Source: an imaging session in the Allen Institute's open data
# A motor cortex neuron that works hardest after it has been paid

In this session a mouse could earn water in only one way: by making one chosen neuron in its motor cortex active after a tone. The neuron earned 71 rewards, yet it responded at most weakly to the tone and showed no measurable improvement. Its longest stretches of strong activity came after the water. About three seconds after the first lick, it reached a second wave as large as the burst that had earned the drop. It was often still active at the next tone, which gave that trial a head start.

Beside this neuron, and largely independent of it, a small group of cells switched on a third of a second before the tongue touched the spout, while one other cell switched off. The neuron that produced the reward and the neurons that accompanied its collection belonged to different groups.

## The cells and the task

The upper layers of motor cortex combine sensory and thalamic input, excite one another, and drive the deeper cells that send commands out of cortex. A brain-computer interface tests how precisely an animal can steer this network, because the experimenter decides which cell matters. In published work with this task, the chosen or "conditioned" neuron roughly doubled its activity within 40 trials while most neighbours changed little (Daie et al., 2026, bioRxiv preprint).

Here 26 hand-picked cells were imaged 125 micrometres deep in primary motor cortex, near the top of layer 2/3, in a male mouse almost six months old. The mouse was bred to make the calcium indicator XCaMP-G in cells that have expressed the glutamate transporter VGLUT2. The cells are therefore presumably excitatory. VGLUT2 is better known as a marker of thalamic input to cortex, so labelled axons may add to the background. The mouse's earlier training is not recorded.

Each trial began with a tone and the spout out of reach. When the conditioned neuron's fluorescence exceeded a threshold, the spout stepped closer, faster for a brighter signal. If it covered 6 millimetres within ten seconds, a lick released water. After a reward the neuron had to stay below threshold for half a second, and the next tone came about two seconds later.

The spout arrived on 73 of 125 trials, and the mouse collected 71 of those rewards. The session lasted half an hour, with five restarts and several threshold changes, and included one stretch of 58 trials at a constant threshold. The link between cell and spout was tight: the neuron's trace alone reproduced the outcome of 121 of the 125 trials. Activity below is given as percent above a cell's resting fluorescence, and changes as points on that scale.

## Water is followed by a second wave

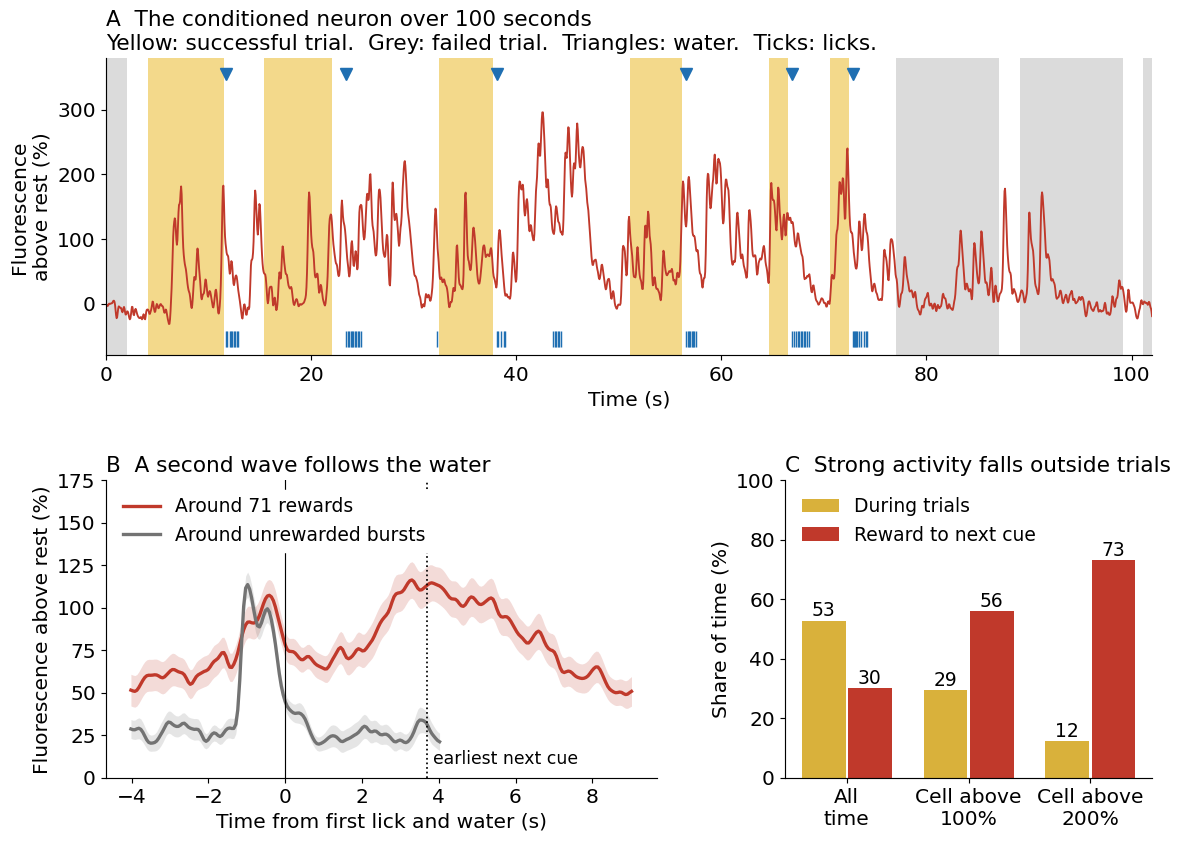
The conditioned neuron averaged 34% above rest during trials. In the last second before the spout arrived it reached 101%, a burst the task guarantees. It eased to 70% while the mouse drank, in bouts that typically lasted 1.6 seconds. Then it climbed again, averaging 107% between 2.5 and 3.5 seconds after the first lick, before any new tone could sound. Randomly placed windows averaged 51%, and none of 5,000 random placements came close. The wave peaked at 3.3 seconds and had largely subsided by eight. It was variable, exceeding 50% after 51 of the 71 rewards and 100% after 35.

The intervals between a reward and the next tone made up 30% of the recording but held 73% of the time the neuron spent above 200%. Trials made up 53% of the recording and held 12%. The rules exaggerate this contrast, since strong activity ends a trial and prolongs the pause after it. They cannot create the rise at a fixed delay after water.

The wave was not the tail of the earning burst. Its size was barely related to the size of that burst (rank correlation below 0.2). Three seconds on, bursts that earned nothing had left the neuron at 24%, whereas rewarded bursts of similar size were followed by 80%. Those unrewarded bursts came from quieter periods, so a better test lies in twelve trials on which the mouse waited over four seconds before licking. Three seconds after the spout arrived, the neuron stood at 40%. Three seconds after the lick it stood at 129%, and it was higher on eleven of the twelve. The wave followed drinking and not the spout's arrival.

Its timing followed the start of drinking more closely than the end. It was halfway up 2 to 2.5 seconds after the first lick, whether the bout lasted about one second or more than two.

Daie and colleagues also saw conditioned neurons active after reward, and attributed this to lingering activity from the end of the trial. In this cell the dip and renewed rise point to fresh input. Other work shows that motor cortex neurons respond to reward (Lee et al., 2022, eLife). The input here could be a slow reward signal, or could accompany swallowing, grooming or a shift of posture. These are guesses, because body movements were not measured.

## A reward leaves the next trial a head start

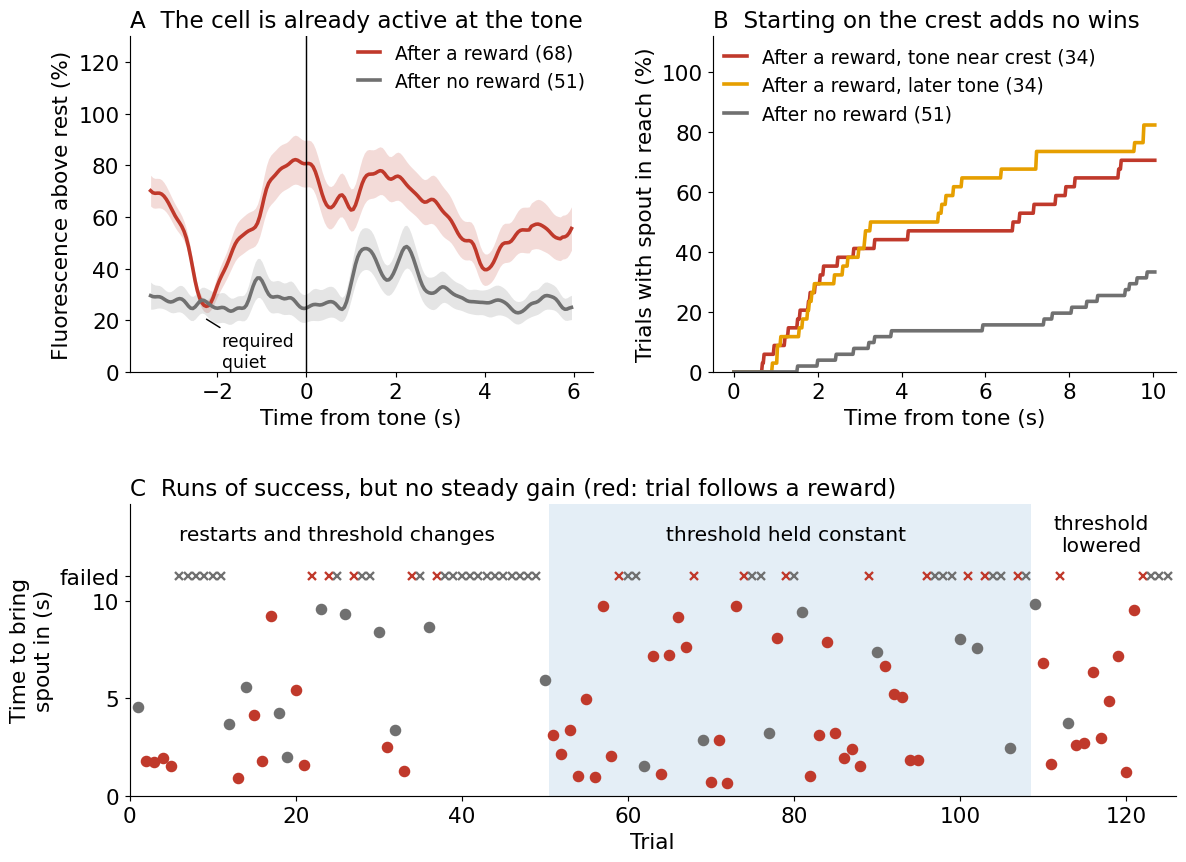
The required half second of quiet did not clear the wave away. The neuron often met the requirement during its dip, while the mouse was still drinking. On 34 of 68 occasions the next tone then sounded 3.7 to 4.5 seconds after the water, near the crest of the wave.

Just before the tone, the neuron stood at 80% if the previous trial had been rewarded and 26% if it had not. After a reward the spout arrived on 52 of 68 trials (76%), in a median of 2.8 seconds. After no reward it arrived on 17 of 51 (33%), in a median of 7.4 seconds. Even among trials that followed a reward, higher activity before the tone predicted a quicker arrival (rank correlation −0.50).

Easy and hard stretches would also produce runs of success, and they explain much of this. Shuffling outcomes among nearby trials with the same threshold preserved about 70% of the tendency for one success to follow another. The remainder was borderline (p from below 0.01 to 0.2, depending on which trials count as nearby). Within the constant-threshold stretch, success was 76% after a reward and 42% otherwise, and activity before the tone was 81% against 33%.

The head start bought speed more clearly than wins. After rewards in that stretch, the more active half of the starts brought the spout in after 1.9 seconds and the quieter half after 5.0, yet they succeeded about equally often (15 of 19 and 15 of 20). Across the session, trials that began near the crest succeeded on 24 of 34 occasions. Those that the neuron's continuing activity had delayed, typically to nine seconds after the water, succeeded on 28 of 34.

The quick arrivals probably reflect a loop through the apparatus: activity brings water, drinking is followed by more activity, and that activity moves the spout again. The runs may owe as much to slow swings in arousal. No water was given or withheld at random to separate the two.

## The neuron showed no sign of learning

Trials that followed no reward show the effect of the tone on a quiet cell. There the conditioned neuron went from 28% before the tone to 41% one to two and a half seconds after it. A small response may be real, but it appeared on only 29 of 50 trials and did not grow with practice. Across all trials, activity in the first three seconds averaged 55%, 64% and 47% in successive thirds of the session. This alone says little, because Daie and colleagues chose neurons with weak tone responses and found that they gained activity mainly late in the trial.

Nor, however, was the neuron's activity well placed in time. In the constant-threshold stretch, its trace replayed from the real tones brought the spout in on 62% of trials. Replayed from random moments, it did so on 65%. The real trials were no better than arbitrary ten-second slices of the recording, many of which include a second wave.

Success in that stretch actually fell, from 16 of 20 trials to 13 of 19 and then 9 of 19. Over the last 17 minutes the neuron's resting fluorescence fell by 32%, against a median of 14% in the other cells, so a fixed threshold became harder to reach. If its whole signal dimmed in proportion, as with bleaching or a drift in focus, the last third would otherwise have yielded 17 successes. If only its resting level fell, as with a loss of steady firing, the figure is 12. Dimming thus explains some or all of the decline. When the experimenter lowered the threshold, 12 of the next 13 trials succeeded, before the last four failed.

The second wave exceeded 50% at three seconds after only one of the first seven rewards, but after 50 of the next 64. Several of those seven were followed by later surges, however, and the wave did not grow over the last 51 rewards. Shifting thresholds may have given the circuit too unsteady a target for learning.

## Four cells switch on before the tongue touches the spout

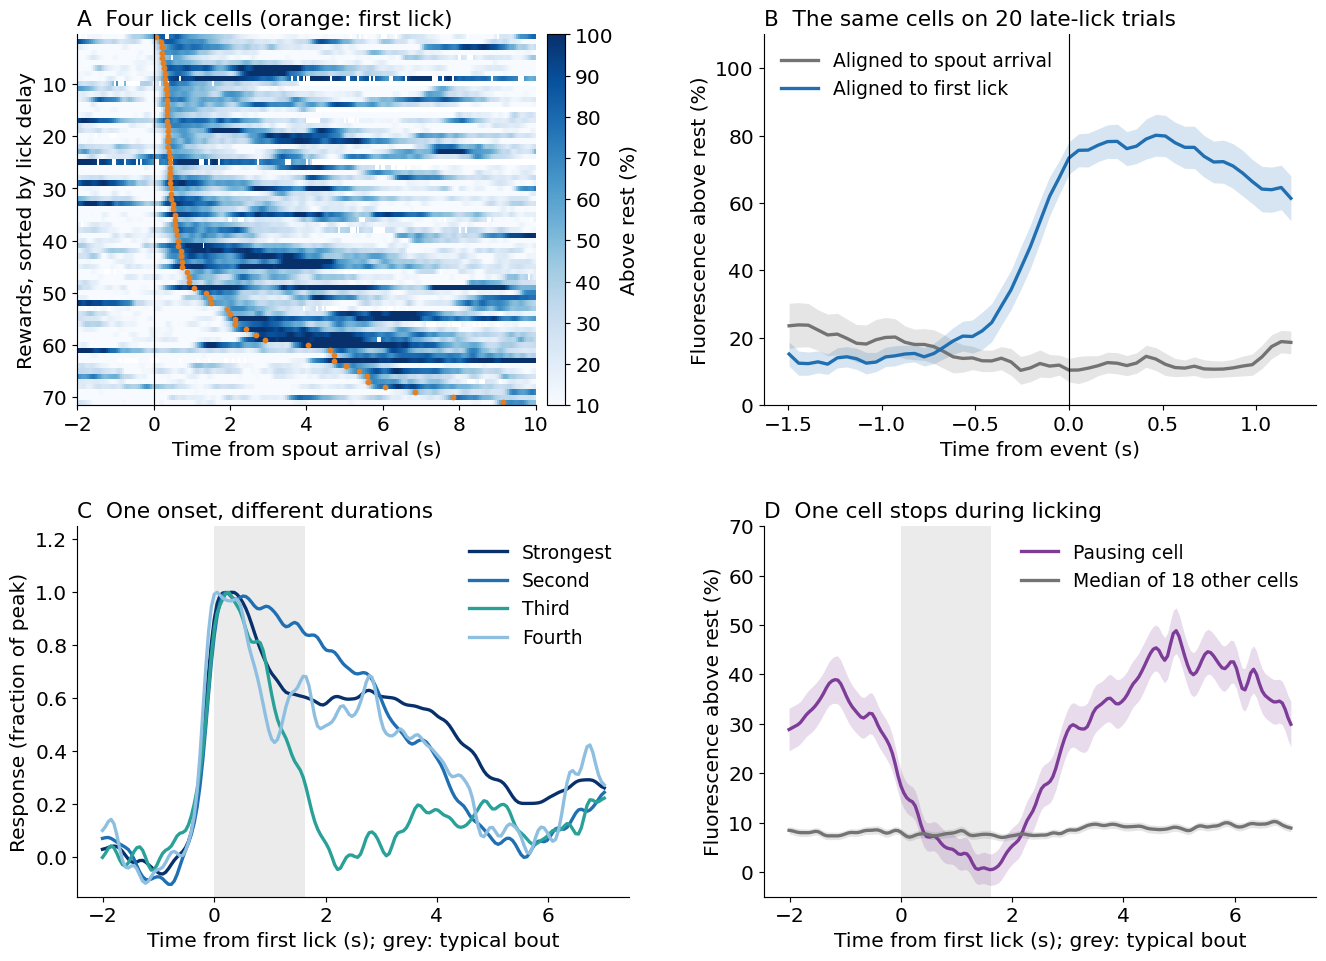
Seven of the 26 cells changed reliably in the first second of licking, compared with randomly shifted lick times. Four rose clearly, by 119, 42, 21 and 16 points, each on at least 87% of rewards. Two rose weakly and one fell. The four lick cells and the falling cell responded in the same direction in the first 20 rewards as in the remaining 51.

The four began to rise together, reaching a fifth of their peak 0.30 to 0.34 seconds before the first tongue contact. No order among them could be resolved. They ended differently: on average one was back at rest within about two seconds, whereas the two strongest stayed above half their peak for 4.2 and 3.3 seconds, well beyond the last contact of a typical bout.

The mouse usually licked about 0.6 seconds after the spout arrived, but on 20 trials it waited between 1.5 and 9 seconds. On those trials the four cells ignored the arrival and rose only when the lick was about to come. They also rose for 27 further lick bouts that released no new water, the strongest by 90 points. They therefore follow the act of licking more closely than the spout or the delivery of water.

Their warning was short. On single late-lick trials, the group distinguished the last quarter second before contact from ordinary waiting with a score of 0.92, where 0.5 is chance and 1 is perfect. A quarter second earlier the score was only 0.64, and at one second it was near chance. These cells showed no long build-up to the lick. They probably share an input tied to starting the mouth movement. Because the jaw and tongue move before contact, the lead does not prove that the cells command the lick.

Licking also moved the brain, by an estimated 0.7 micrometres. Judged from periods without licks, such movement would account for at most 9 points in any of the four cells. A harsher correction, which removes everything that varies with brain movement, still left at least 40% of each response and about 80% of the conditioned neuron's second wave. The two weak responders may be artefacts. The median of 18 other cells stayed flat, although seven of them rose or fell by 3 to 8 points later in the bout, possibly in part through movement.

## One cell pauses for licking, and one for the start of a trial

The falling cell was active through most of the session and stopped when the mouse drank. It dropped from 34% before licking to 2% one to two seconds into the bout, then recovered to 43% by four to six seconds. It also dropped, by 25 points, for the bouts that released no water. Its recovery overlapped the conditioned neuron's second wave. A typical reward thus set off a sequence: lick cells on and pausing cell off, then a return of the pausing cell and the conditioned neuron.

The start of a trial pushed the strongest lick cell the other way. After unrewarded trials, with no drinking to recover from, it fell from 24% to 9% within about a second of the tone (p < 0.01). The other three lick cells did not change, and the pausing cell tended to rise, by about 8 points. So the trial's start did reach this patch of cortex, but its clearest effect was to quieten a cell that had no control over the spout. The spout is reset just before the tone, so either could be the trigger.

In another task, a brief suppression of mouth-related sensorimotor cortex helps mice to withhold premature licks (Esmaeili et al., 2021, Neuron). Something similar may happen here when the spout is out of reach. Local inhibition between the lick cells and the pausing cell would explain their opposition, but so would opposite inputs from elsewhere.

## The conditioned neuron stands outside the lick group

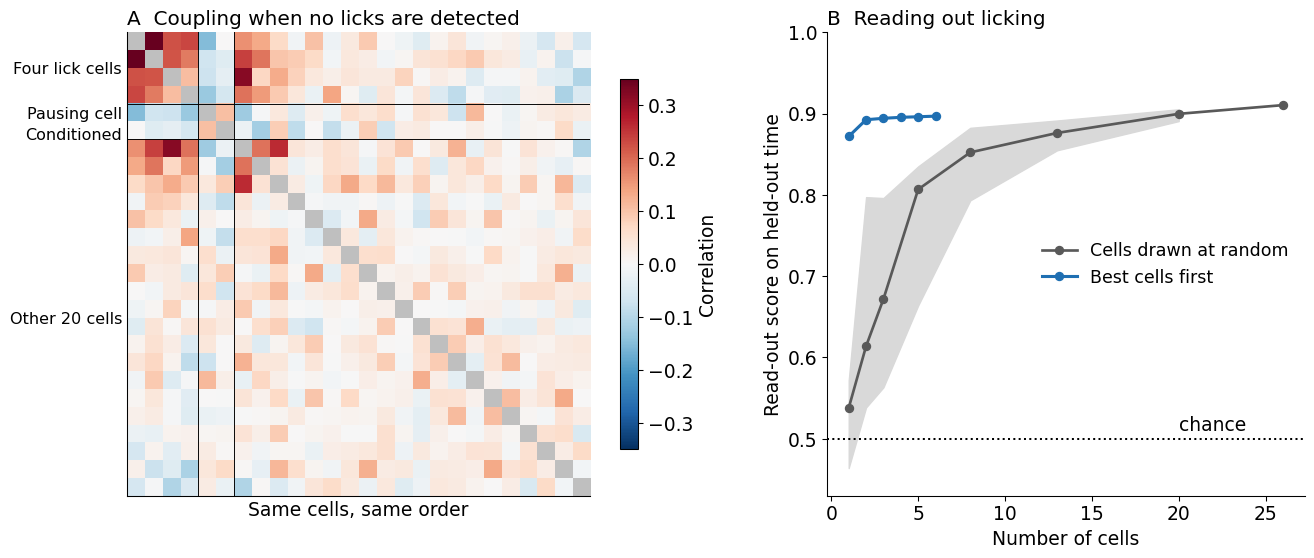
Most cells shared little. The median correlation between pairs, over half-second intervals, was 0.02. The four lick cells averaged 0.43 with one another and −0.24 with the pausing cell.

This grouping persisted through 14 minutes that lay well away from any detected lick. The lick cells still correlated at 0.22, where shifted traces gave less than 0.05, and they still opposed the pausing cell, at −0.11. Three more cells leaned towards the group, at 0.10 to 0.23. Removing brain movement and shared background left the coupling within the group nearly unchanged. No two traces shared enough frame-to-frame noise to be the same cell. The group may be wired together, or it may follow mouth movements that never touched the spout.

The conditioned neuron was not a member. Its correlation with the lick cells was 0.17 over the whole session, because both were active around rewards, and −0.03 away from licking. It leaned weakly towards the pausing cell instead, at 0.12. When it burst during trials without licking, the pausing cell tended to rise by 3 to 9 points, and no other cell followed consistently. Its bursts were therefore not part of a general surge across the field. Whatever drives it reaches few of the sampled cells, although it may have many partners among the neurons that were not measured.

## A few cells repeat the same licking signal

On stretches of the recording held out for testing, all 26 cells together distinguished half-seconds with licks from those without at a score of 0.91. Shifted traces scored 0.51. The best single cell reached 0.87 and the best two reached 0.89, yet the other 24 still scored 0.86 without them. A cell drawn at random typically scored near chance, five scored 0.81 and eight scored 0.85. Without the seven lick-modulated cells, the remaining 19 scored 0.71.

The signal was thus concentrated in a few cells that largely repeated one another, as expected if they share a drive. Brain movement alone also revealed licking, at 0.84 to 0.91, so a high score is not itself evidence of a neural code. That evidence comes from the size, sign and selectivity of the individual responses.

## What this session suggests

These are 26 selected cells in one mouse, and their proportions do not describe the layer as a whole. Within that limit, they show a small group tied to the start of licking, a cell opposed to it, and a separate neuron that surges about three seconds after water. With that last neuron in control of the spout, activity left over from one reward probably hastened the next. A success rate near 60% and long winning runs arose with no measurable gain in control. Delaying the next tone at random, or giving free water, would test whether the second wave supplied any of those wins.

